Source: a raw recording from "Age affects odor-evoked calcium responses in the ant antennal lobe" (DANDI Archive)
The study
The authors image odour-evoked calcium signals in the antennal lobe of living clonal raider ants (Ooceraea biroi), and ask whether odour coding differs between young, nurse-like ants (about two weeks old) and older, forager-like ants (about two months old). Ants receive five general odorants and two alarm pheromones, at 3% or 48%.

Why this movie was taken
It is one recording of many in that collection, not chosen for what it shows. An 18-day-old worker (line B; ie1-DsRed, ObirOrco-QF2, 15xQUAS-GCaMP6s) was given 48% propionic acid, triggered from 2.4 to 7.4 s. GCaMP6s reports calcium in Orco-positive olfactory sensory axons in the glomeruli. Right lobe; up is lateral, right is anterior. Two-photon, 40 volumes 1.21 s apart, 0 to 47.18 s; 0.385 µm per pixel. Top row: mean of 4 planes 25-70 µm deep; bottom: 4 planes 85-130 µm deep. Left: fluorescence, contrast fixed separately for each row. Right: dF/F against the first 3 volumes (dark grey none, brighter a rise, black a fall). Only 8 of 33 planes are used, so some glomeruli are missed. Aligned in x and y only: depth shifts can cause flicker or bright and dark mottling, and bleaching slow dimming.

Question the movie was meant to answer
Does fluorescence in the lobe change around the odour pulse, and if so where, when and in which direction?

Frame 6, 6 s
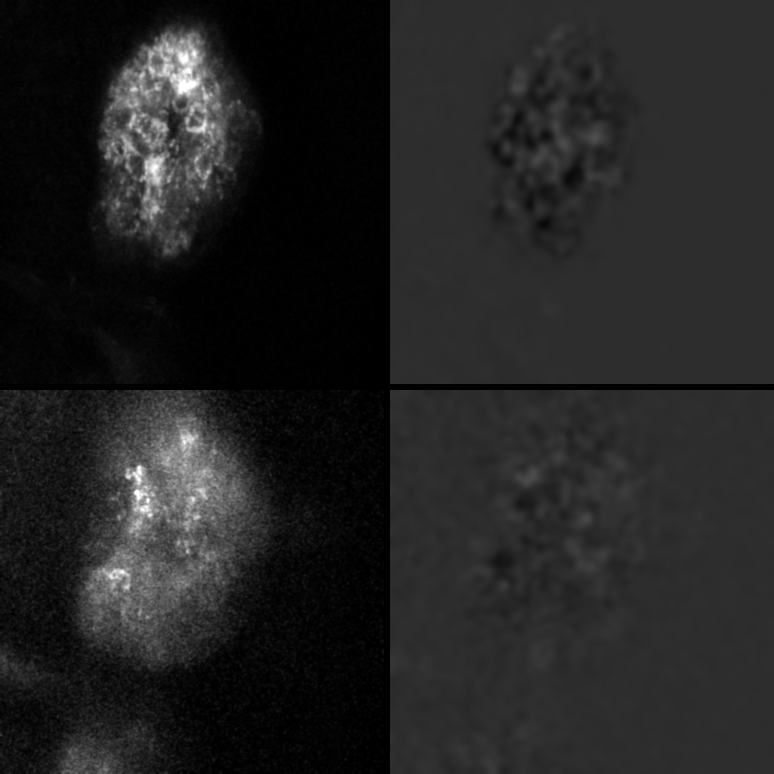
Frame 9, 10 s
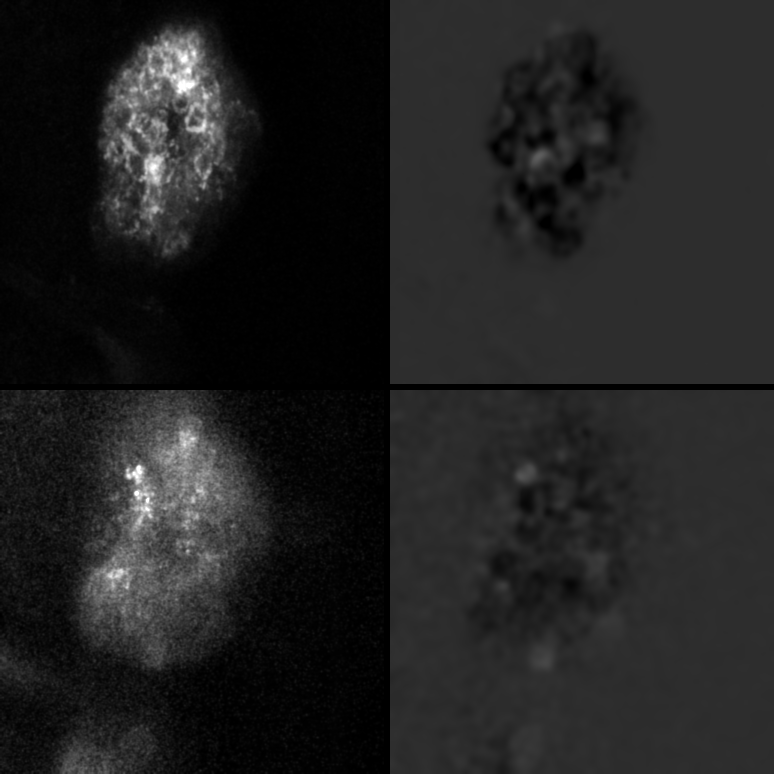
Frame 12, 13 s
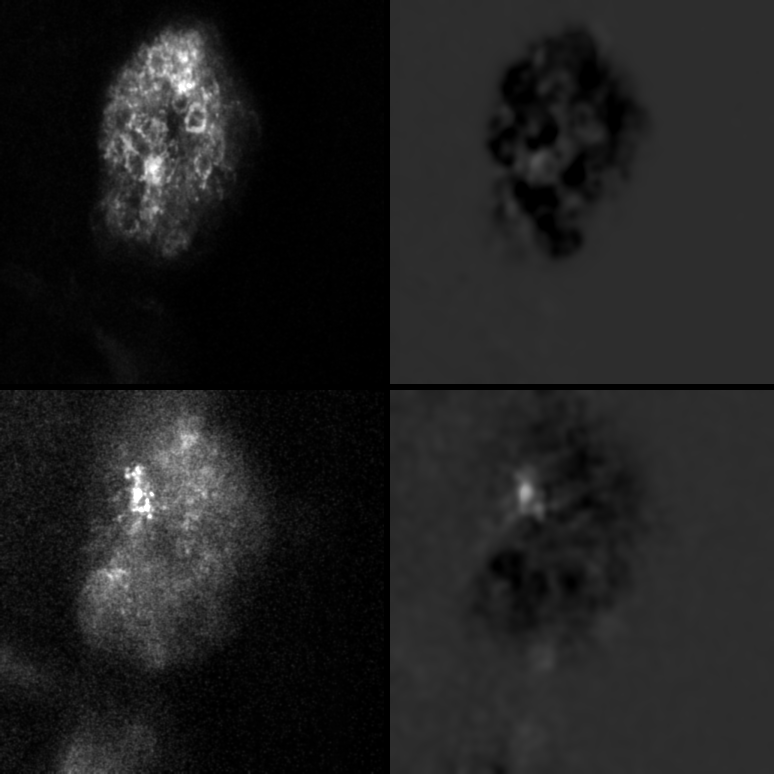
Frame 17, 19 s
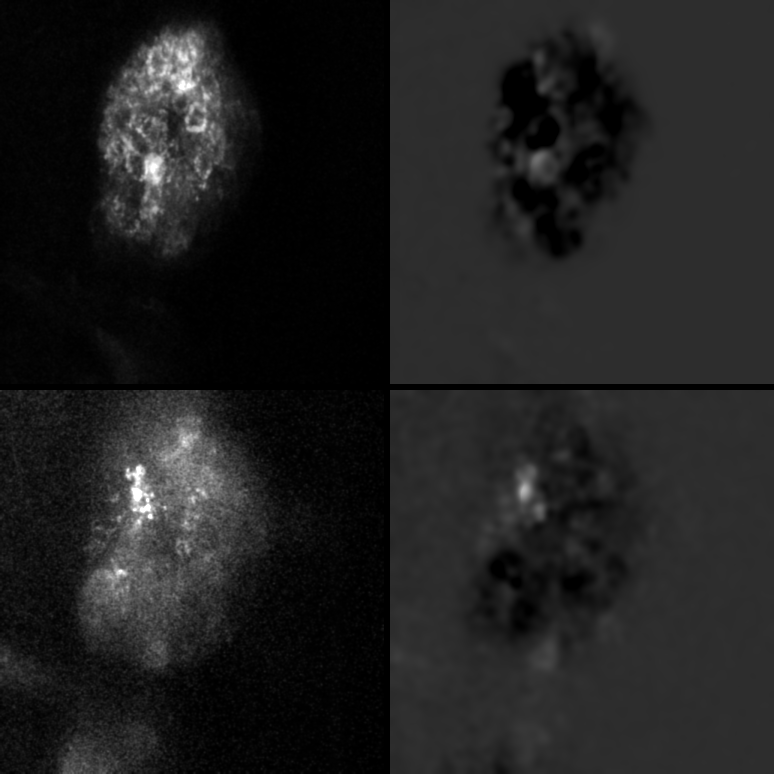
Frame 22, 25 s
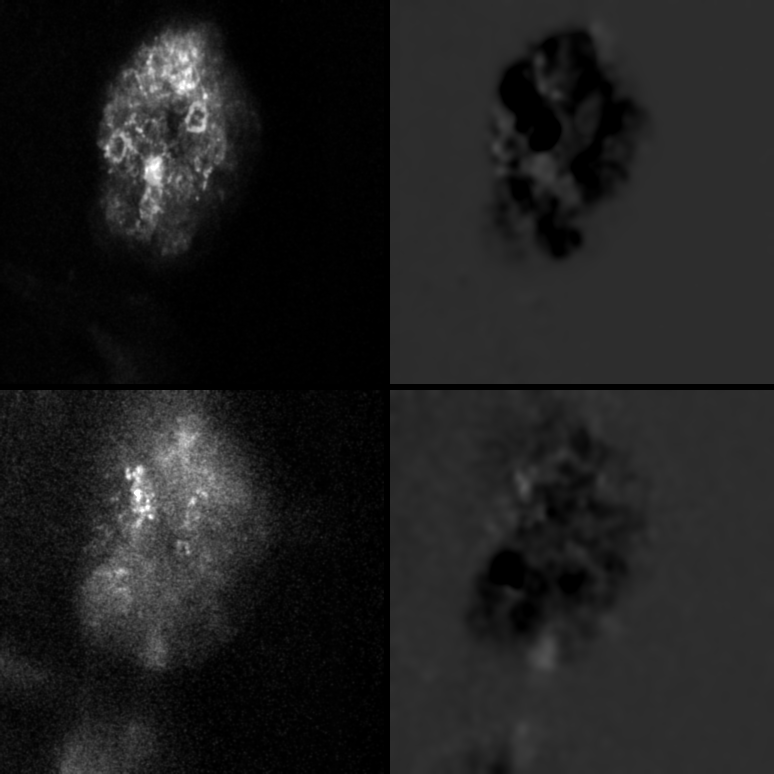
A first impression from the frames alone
Lobe-wide loss of Orco-axon fluorescence starts late in the acid pulse, deepens after it, then plateaus. Seen: the typical shallow patch is about 4% below rest at 6 s, 12% at 10 s and near 20% from 15 s; the deep planes follow, and neither recovers. A delayed start and plateau do not fit bleaching alone. The earlier notes report 15-27% falls in three other 48% propionic acid recordings and a smaller fall with the alarm pheromone in this ant. Established: odours can suppress basal firing in fly sensory neurons, and GFP-based sensors dim in acid. Inference: broad silencing, acidification of axons or a lasting depth shift could each explain it; the outlines show that movement contributes.

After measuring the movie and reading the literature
Acid trials dim some ant glomeruli more
In both of the two acid trials examined from one young raider ant, largely the same patches of the smell centre lost about a third or more of their calcium-sensor glow while other patches lost little, a pattern that probably reflects silenced input neurons but that movement of the brain in depth could still explain.

The tests that would settle this, 3D registration of all planes and blank-air or 3% acid trials, could not be run. The rows average four planes 15 um apart, and a repeatable shift in depth could by itself dim some glomeruli and spare others.

What is seen. In this recording median shallow fluorescence change goes from -3% at 6 s to -10% at 9.7 s and about -17% from 15 s, with the deep planes following. A fit puts onset at 6.25 s here, but at 0.25-5.5 s in the other acid movies and at 6.5 s (shallow) in the pheromone trial. Timing alone therefore does not tie the fall to the acid.

The first reader called the fall lobe-wide. It is widespread but uneven: 23% of shallow area falls more than 30% and 18% stays within 10%. By eye, whole glomeruli fade beside persistent bright rings. All four 48% acid movies (three ants) show strong patchy falls at 16-23 s; neither non-acid movie does then, though 3% 3-hexanone falls late.

The main test is one pair of acid trials in one ant. Areas chosen in one trial fell 23-30 points more than stable areas in the other trial in shallow planes and 19-27 in deep planes, outside all displaced-ROI controls; the deep margin is modest. The single pheromone trial shows no such difference. After removing brightness, position and movement terms, the late acid maps still agree (r 0.71 and 0.55) and the main acid-pheromone maps do not (-0.05 and 0.17). Fast movement dips look alike across odours but unlike the slow fall.

What speaks against. Early in the response the raw acid map resembles the pheromone map as much as the acid repeat, and acid-pheromone agreement reappears weakly at the end. Movement-type terms explain a third to two thirds of the main late maps. Poorly matched patches fall more, structure in the repeat is less preserved where the fall is strong, and this ant's acid trials deform more than its pheromone trial. Stable areas also dim by several percent to 18%.

My reading, inferred and untested as to cause: about 60% selective inhibition of ongoing activity in Orco axons, 30% slow repeatable displacement, the rest bleaching or acidification. The site of any inhibition is unknown.

The source paper reports only a very small negative deflection in two glomeruli. The nearest result is in flies, where propanoic and acetic acid gave negative calcium responses in some glomeruli. What would be new is the breadth and duration in an ant. It is a lead worth reanalysing in 3D, not an established response.

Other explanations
- Slow depth displacement, repeatable with acid: about 30% as main cause, near certain as contributor. Could averaging have produced the pattern? Yes: each row averages 4 planes 15 um apart, so a shift of a few um could dim a glomerulus cut near its edge and spare its neighbour, and the same shift in the same ant would repeat the map. For: this ant's acid trials deform more (1.0 and 1.2 px) than its pheromone trial (0.5 px), though one acid movie (0.7 px) is below the 3-hexanone movie (0.8 px). Against: survival after motion regressors and mismatch with fast dips, but a slow drift may be a different mode and the regressors are in-plane plus dips only.
- Bleaching: about 5% as main cause. Against: delayed fit here, selectivity, partial recovery in the repeat. For: in 16045681 (and shallow 16042777) decay from 0 fits about as well.
- Acid dimming of GCaMP in axons: about 5%. Uniform acidification would not be this patchy; local acidification is untested.
- Uniform lobe-wide silencing: not supported.
- Site of any inhibition (receptor, sensillum, local neurons): untested.

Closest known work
Nearest: PMC5960692 (opened by keyword), fly calcium imaging of ORNs and PNs: 'Acetic acid (AceA) and propanoic acid (ProA) induced negative responses in some glomeruli during the stimulus', sometimes with positive off responses. Same acid and sign. Left as new, if the signal is calcium: an ant, a large share of the imaged area, and tens of seconds.
- PMC6957311 (opened): chloride imaging of fly Orco axons; strong odour- and glomerulus-specific plus weaker global inhibition, no complete recovery before 120 s. Differs: chloride sensor, fly.
- PMC5676773 (opened by keyword): fly odours lower constitutive receptor activity and OSN GCaMP signals. Differs: single OSN types, other odours.
- PMC2841603 (opened by keyword): carpenter ant, 12% of responses inhibitory, projection neurons.
- PMC11265976 (source, opened): small negative deflection in two glomeruli.
- PMC13733831 (abstract only): spontaneous activity in pupal raider ant OSNs.
- PMC10334690, tried as the group's earlier imaging paper, was not in the open collection.

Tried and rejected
- Could not run: 3D registration, blank air, 3% acid, other acids, third repeat, pH sensor, matching between ants.
- Bleach-from-0 fit: worse in main; not worse in 16045681.
- Fast-dip template: does not resemble the slow fall; similar across odours.
- Local slip: +/-6 px patch matching leaves a fall in well-matched patches, but cannot correct depth.
- Displaced-ROI null: deep null is biased (mean -0.10 and -0.07 between acid trials) by large-scale gradients; observed values exceed it only modestly (-0.265 vs null minimum -0.246; -0.187 vs -0.155). No displaced null was run for the partial correlations.
- Baseline between trials: shallow fall-to-stable ratio 1.14-1.17 in 16039807, 0.78-0.88 in the main and pheromone trials. Trial order and position differ, so this could be carry-over or displacement.

